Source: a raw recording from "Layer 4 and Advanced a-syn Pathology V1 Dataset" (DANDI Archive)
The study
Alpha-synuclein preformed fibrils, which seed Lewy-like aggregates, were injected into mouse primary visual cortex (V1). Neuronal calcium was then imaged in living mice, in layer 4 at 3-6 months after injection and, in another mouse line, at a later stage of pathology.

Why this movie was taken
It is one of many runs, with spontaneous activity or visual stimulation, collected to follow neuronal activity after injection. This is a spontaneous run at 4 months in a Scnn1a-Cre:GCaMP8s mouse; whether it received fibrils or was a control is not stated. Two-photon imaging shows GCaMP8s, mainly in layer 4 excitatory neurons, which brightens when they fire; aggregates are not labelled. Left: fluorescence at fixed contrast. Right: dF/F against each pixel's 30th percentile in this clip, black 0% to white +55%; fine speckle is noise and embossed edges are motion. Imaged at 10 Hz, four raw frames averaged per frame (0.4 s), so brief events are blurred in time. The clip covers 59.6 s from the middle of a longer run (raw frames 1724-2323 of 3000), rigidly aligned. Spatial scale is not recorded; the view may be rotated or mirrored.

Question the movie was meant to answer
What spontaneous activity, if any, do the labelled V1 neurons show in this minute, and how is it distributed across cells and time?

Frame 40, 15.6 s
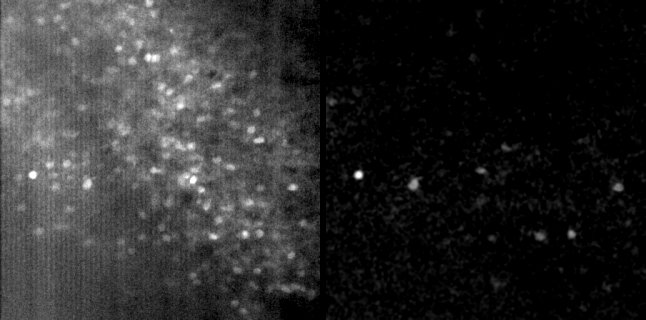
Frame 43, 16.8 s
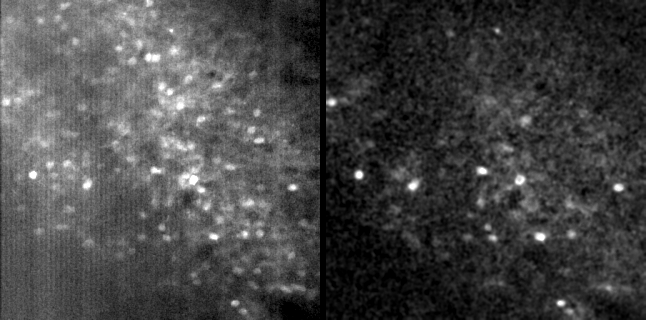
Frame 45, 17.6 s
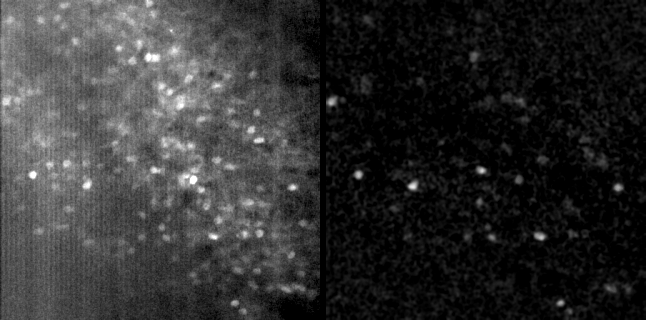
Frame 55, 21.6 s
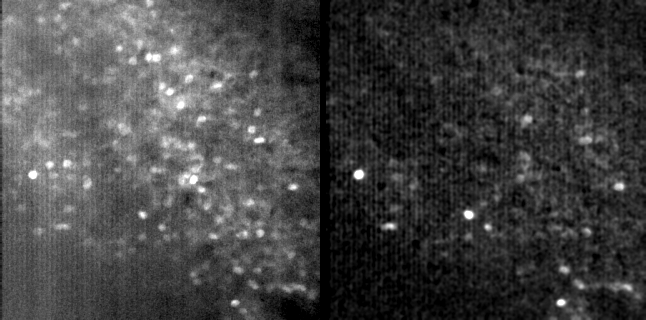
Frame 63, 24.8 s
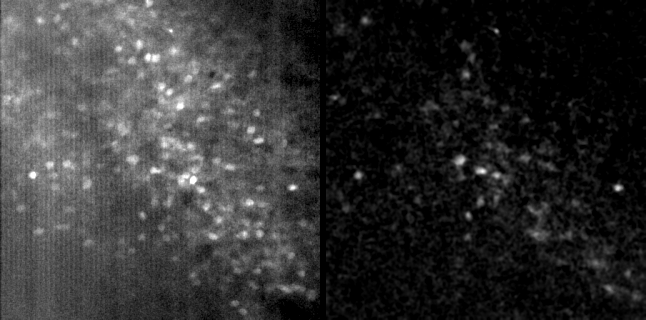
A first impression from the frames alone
A widely separated pair of neurons, often with a third cell, keeps returning together through several recruitments. Seen: the far-right cell and the upper left-of-centre cell appear together at 15.2, 16.8, 17.6, 18.4, 23.6, 24.8-25.2, 34.0-37.2, 38.8 and 40.8-41.2 s. Both are weak or faint at 27.2 and 28.8 s. The soma below the left-of-centre cell joins at 16.8-17.6, 25.2, 34.0-37.2, 38.8 and weakly at 41.2 s. Many somata lying between the two distant cells stay quiet. The notes describe these cells separately and do not name them as a recurring group. The pair separates at the end: the far-right cell fires at 57.6-59.6 s without its partner. Established: V1 excitatory cells that share connections or inputs tend to be co-active. Inference: this may be a distributed ensemble selected by common input rather than by proximity. High activity rates in both cells would also produce overlap by chance, and the group was chosen after viewing.

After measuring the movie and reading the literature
Distant V1 neurons repeatedly active together, within larger group
Three brain cells, one far from the other two in the picture, do brighten together during this minute, but they belong to a larger scattered set sharing two long active spells, and the distant pairing could only be checked in this one clip.

What cannot be tested comes first: these cells could not be found in two other movies of this mouse, and held-out frames, behaviour and stimulation are unavailable. The distant pairing rests on one minute.

The co-activity itself is there. With surrounding neuropil subtracted, the far-right cell (A) and the left-of-centre cell (B) correlate at 0.77, A and the soma below B (C) at 0.65, B and C at 0.86, whatever mask size or neuropil weight is used. A and B are on together in 27% of frames against 13% expected.

Selection weakens it. Chosen from all distant pairs, A-B has a chance probability of 0.05 and A-C of 0.80; only B-C is secure, at 0.008. Slow and fast parts of A-B lie near their chance maxima, and outside the claimed window A-B falls to 0.43.

In time, this is mainly two long spells, about 14.8-28 s and 33.6-45 s. Three of five A onsets fall within a frame of a B onset (p=0.08). B and C rise without A at 8.8 s; A rises at 57.2-57.6 s with only a weak B.

The group is not private. Eighteen of 153 other spots follow A and B above 0.5, against at most four by time shift, and eleven do so in both halves. The leading component of the other cells predicts A, B and C at 0.59-0.69. Yet after removing three such components A-B remains 0.52, so a more specific link is not ruled out. B onsets coincide with field-wide onsets in five of eight cases (p=0.02), A's in three of five (p=0.08).

Motion is not excluded. Background-texture components track the cells; removing them leaves A-B at 0.20-0.29 with wide masks. They may be real neuropil activity. Against focus shift, backgrounds are equally alike within and between states, and A and B barely follow measured motion. Four-frame averaging blurs order below 0.4 s but cannot make ten-second spells.

I conclude, at about 70%, that in this clip the three cells belong to a larger scattered set active in the same slow spells. Whether input, brain state or wiring causes it is untested. All four other movies, from three mice, show more correlated distant pairs than chance, but say nothing of these cells. Spontaneous ensembles in V1 are published for layer 2/3 (PMC8376248); only the layer 4-targeted example is left as new. A synuclein link is untestable: injection status is unknown, and the nearest fibril study found raised correlation only during whisking (PMC8643497).

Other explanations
1. Chance overlap of slow, active cells selected by eye. For: A-B family-wise 0.05, A-C 0.80, slow and fast A-B parts near null maxima, 3 of 5 onsets. Against: pair-specific p=0.007; 18 followers against at most 4; 87 distant pairs above 0.6 against 5. About 20% for A-B; under 5% for B-C.
2. Focus shift or motion. For: texture components track the cells up to 0.68 at 30 px exclusion, and A-B falls to 0.20 (30 px, 89th percentile of pairs) to 0.29 (40 px, 94th); on-minus-off background difference repeats weakly between spells (0.23). Texture may carry real neuropil activity. Against: on/off backgrounds as alike (0.984, 0.983) as on/on (0.984); compact somata, 31 spots above +0.4 and 8 below -0.4, A, B and C included; motion correlation -0.02 (A), 0.16 (B), 0.26 (C). About 10%; depth was not measured, so not excluded.
3. Scan-line artefact. Against: same-row distant pairs no more correlated (0.097 against 0.093-0.106). Under 2%.
4. Discrete, selectively wired ensemble. For: A-B 0.52 and B-C 0.59 after three population components; step correlation 0.48-0.56 with field-wide onset frames excluded. Against: A leaves, membership graded, no repeat possible. About 10%, overlaps the main explanation.
5. Fibril pathology: injection status unknown; untestable.

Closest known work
PMC8376248 (passages opened): nearest. Spontaneous ensembles in awake mouse V1, defined by pairwise coactivity against 1000 circular shifts and plotted at true positions; locomotion compared. Same phenomenon and test; differs in layer 2/3, GCaMP6, no synuclein, tracking over weeks. What is left as new here is only an example in a layer 4-targeted GCaMP8s mouse of unknown injection status.
PMC8643497 (passages opened): nine months after striatal fibrils, layer 2/3 somatosensory pair correlations rise during whisking, not when stationary. Differs in area, layer, controls and behaviour.
PMC5030095 (passages opened): layer 2/3 and 4 excitatory V1 cells show similar, context-dependent locomotion responses; no distant-pair result in the passages read.
PMC5519560 (not opened; search text): coherent neuropil correlations across mouse V1.

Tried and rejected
Could not run: held-out raw frames, 10 Hz lags, the same cells elsewhere, behaviour, stimulation, depth.
Processing: averaging four frames blurs events to 0.4 s and can merge sequential firing, so "together" means within 0.4 s; it cannot create 10-s spells. The clip is 60 of 300 s and was not chosen for this pair; the frame window was chosen after viewing. dF/F baselining acts pixel by pixel and my traces come from the fluorescence panel with gamma inverted (8-bit; clipping about 1% of A, 0.5% of B, none of C). One optical plane: depth projection is not involved, but out-of-focus light is.
Rejected: same-row artefact. Texture test with 7-px masks gave A-B -0.03; the cells' own halos may leak in, so repeated at 30-40 px. Field matching failed while its control worked. Bright central cell is 45% saturated; unused. My draft gave fourteen followers; that list had been cut at 14, and the full count is 18.

